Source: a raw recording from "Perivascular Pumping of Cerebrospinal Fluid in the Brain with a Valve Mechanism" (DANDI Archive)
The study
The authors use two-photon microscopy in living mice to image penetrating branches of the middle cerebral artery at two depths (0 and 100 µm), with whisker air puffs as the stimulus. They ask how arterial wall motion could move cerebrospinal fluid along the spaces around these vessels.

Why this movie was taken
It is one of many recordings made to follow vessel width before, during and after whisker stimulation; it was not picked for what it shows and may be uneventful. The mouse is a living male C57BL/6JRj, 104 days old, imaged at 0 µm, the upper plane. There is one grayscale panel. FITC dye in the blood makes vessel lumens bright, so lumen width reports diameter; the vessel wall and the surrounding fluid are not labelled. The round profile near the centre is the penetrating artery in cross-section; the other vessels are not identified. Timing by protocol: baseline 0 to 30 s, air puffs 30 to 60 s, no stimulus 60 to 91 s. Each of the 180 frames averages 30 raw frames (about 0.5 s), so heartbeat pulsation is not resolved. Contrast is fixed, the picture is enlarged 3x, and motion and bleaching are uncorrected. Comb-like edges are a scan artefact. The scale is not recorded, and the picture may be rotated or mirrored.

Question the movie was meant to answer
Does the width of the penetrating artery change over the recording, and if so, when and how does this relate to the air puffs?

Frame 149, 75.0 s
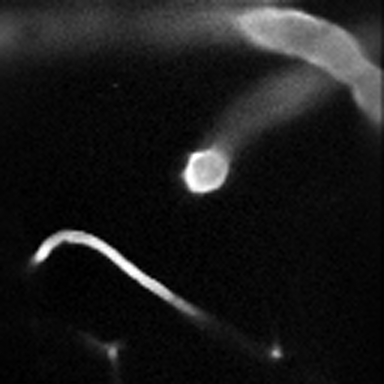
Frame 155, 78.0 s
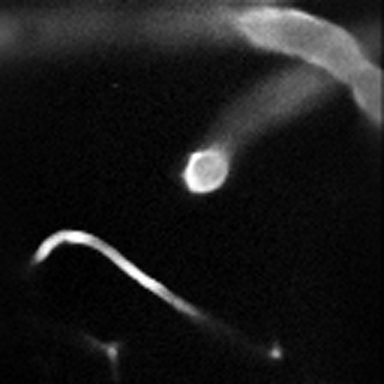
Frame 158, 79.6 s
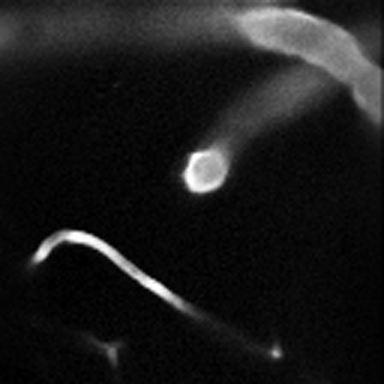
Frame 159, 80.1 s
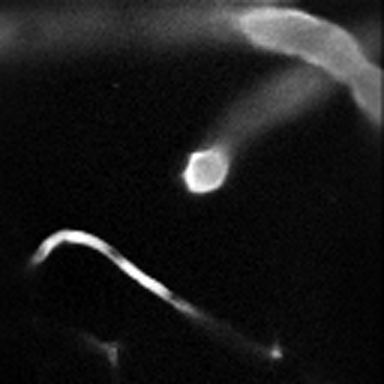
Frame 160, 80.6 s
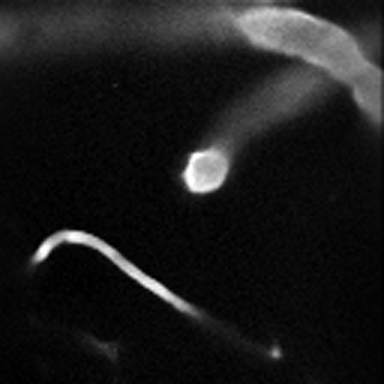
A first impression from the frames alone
Capillary red-cell traffic turns intermittent about 14 s after the puffs, with sharp gaps surviving half-second averaging. Seen: the plasma signal is patchy from about 74 to 87 s, with distinct dim gaps at 80.1, 83.1 and 85.1 s. It is even again within one or two frames, at nearly constant width, and smooth from 87.7 s. Known: FITC stays in plasma, so red cells appear dark, and fast regular traffic should blur out over 30 averaged raw frames. Inference: cells or small clusters probably slowed or paused for much of a frame. The gaps do not return to one fixed point, so a single obstruction is not required. The artery was as narrow at 48 to 56 s without such patches.

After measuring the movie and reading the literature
Brief slowing of blood cells in one capillary
For about 13 seconds one capillary in a mouse brain turned patchy, with dark gaps sharp enough in at least four half-second frames to mean that blood cells were moving slowly; this fits the brief spontaneous slowing already known in healthy brains, and no link to the whisker puffs was found.

What could not be tested comes first. Unaveraged frames and line scans were not available, so speed, a full stop and the identity of the dark bodies are unproved. My clearest-looking track, a crawl in frames 167-171, did not pass a shuffle test (16 of 120 orders do as well).

Dye fills the plasma, so red cells are dark, and brisk flow averages to an even grey over half a second. The looping capillary looks even for most of the recording. From about 73 to 86 s it becomes patchy: unevenness averages 0.131, against 0.064 in the worst other window of equal length, and ends at frame 172. The observation is confirmed.

Four of the 26 frames have gaps 43-51% deep and 18-25 enlarged pixels wide. Averaging can hide motion but hardly invent such gaps: one or two bad raw frames of thirty remove at most about 7%, and the rest of the field stayed sharp. In a simple model a body moving steadily leaves a gap about as wide as its movement, so cells moved no more than about 25 pixels, some two and a half capillary widths, in those frames. In the other 22 frames dips are shallower or absent, and slightly raised brightness suggests fewer cells. Slow flow throughout the 13 s is therefore inferred. Motion leaned toward the bend in 18 of 25 frame pairs, but the puff period leaned the same way (28 of 46), so direction is suggestive only.

The measurement works on a plain case. In mouse 312 dark bodies halt, creep and reverse in a capillary at 6-18 s and 38-68 s. Mouse 307 has a weak possible event; 3 of 5 other movies show none.

The timing to the puffs is not supported: one event, 1 of 2 trials of this capillary, 0 of 5 other movies with that onset, and an episode before puffs in mouse 312. The artery was at baseline width, though its low came 3 s before onset. The cause, whether a white cell, a change elsewhere in the network or pressure, is untested.

Brief stalls and irregular capillary flow in healthy rodents are known. PMC10495839, the nearest paper opened, reports most under 8 s, and a review lists stalling and reversal from 1998. The source paper could not be opened. This is a real but ordinary event; the useful remainder is that this arterial dataset holds such events, with mouse 312 the better example.

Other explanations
1. Sparse, uneven red cells at near-normal speed: about 18%. For: raised brightness, and 22 of 26 frames have only shallower or no distinct gaps. Against: the 4 deep-gap frames, which fast steady motion cannot give in the model.
2. Bad or displaced raw frames in the average: under 2%. One or two of 30 can remove at most about 7%; dips are 43-51%; field sharpness 0.995-0.999.
3. Focus or brain motion: about 2%. Drift smooth, under 1.5 enlarged px; cannot notch one vessel.
4. White cell or aggregate as a gap or as the cause: untested; about 25% as the identity of some gaps, within the best explanation. Two gaps look off-centre; no marker.
5. Artery narrowing or post-puff undershoot as cause: about 5%. Diameter 1.000 of baseline in the window; low of 0.977 at 70 s came 3 s before onset, which speaks for it weakly; 0.994 at 48-56 s gave no patches.

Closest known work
Nearest opened: PMC10495839 (passages). Spontaneous stalls in mouse cortical capillaries by Bessel two-photon; shadows stationary in two or more frames; most events under 8 s; about 13% of capillaries in 10 min at 4-8 months. Same: brief single-capillary flow disturbance, dark shadows, prompt recovery. Differs: here a complete stop is not shown and frames are 0.5 s averages.
PMC12340613 (passages): brief stalls in healthy mice, mostly one time point, with oxygen falls.
PMC13334891 (review, passages): up to 3% of healthy capillaries stalled at any time; lists Kleinfeld 1998 for irregular flow, stalling and occasional reversal (original not available).
PMC10509587, source paper: not available.
Left as new: nothing in kind; only that this open arterial dataset contains such events.

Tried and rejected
Steady crawl in frames 167-171 as a proven track: failed the shuffle test (16 of 120), now only suggestive. Frame-level Mann-Whitney p replaced by a window-shift comparison, since frames are not independent. Frame fault and drift. Field-wide stall: lower-edge capillary dipped to about half at frame 160 but its variability rose little. Link of stall end to arterial dilation in mouse 312: one dilation began before a stall ended and one after. Puff-locked repetition: not found.

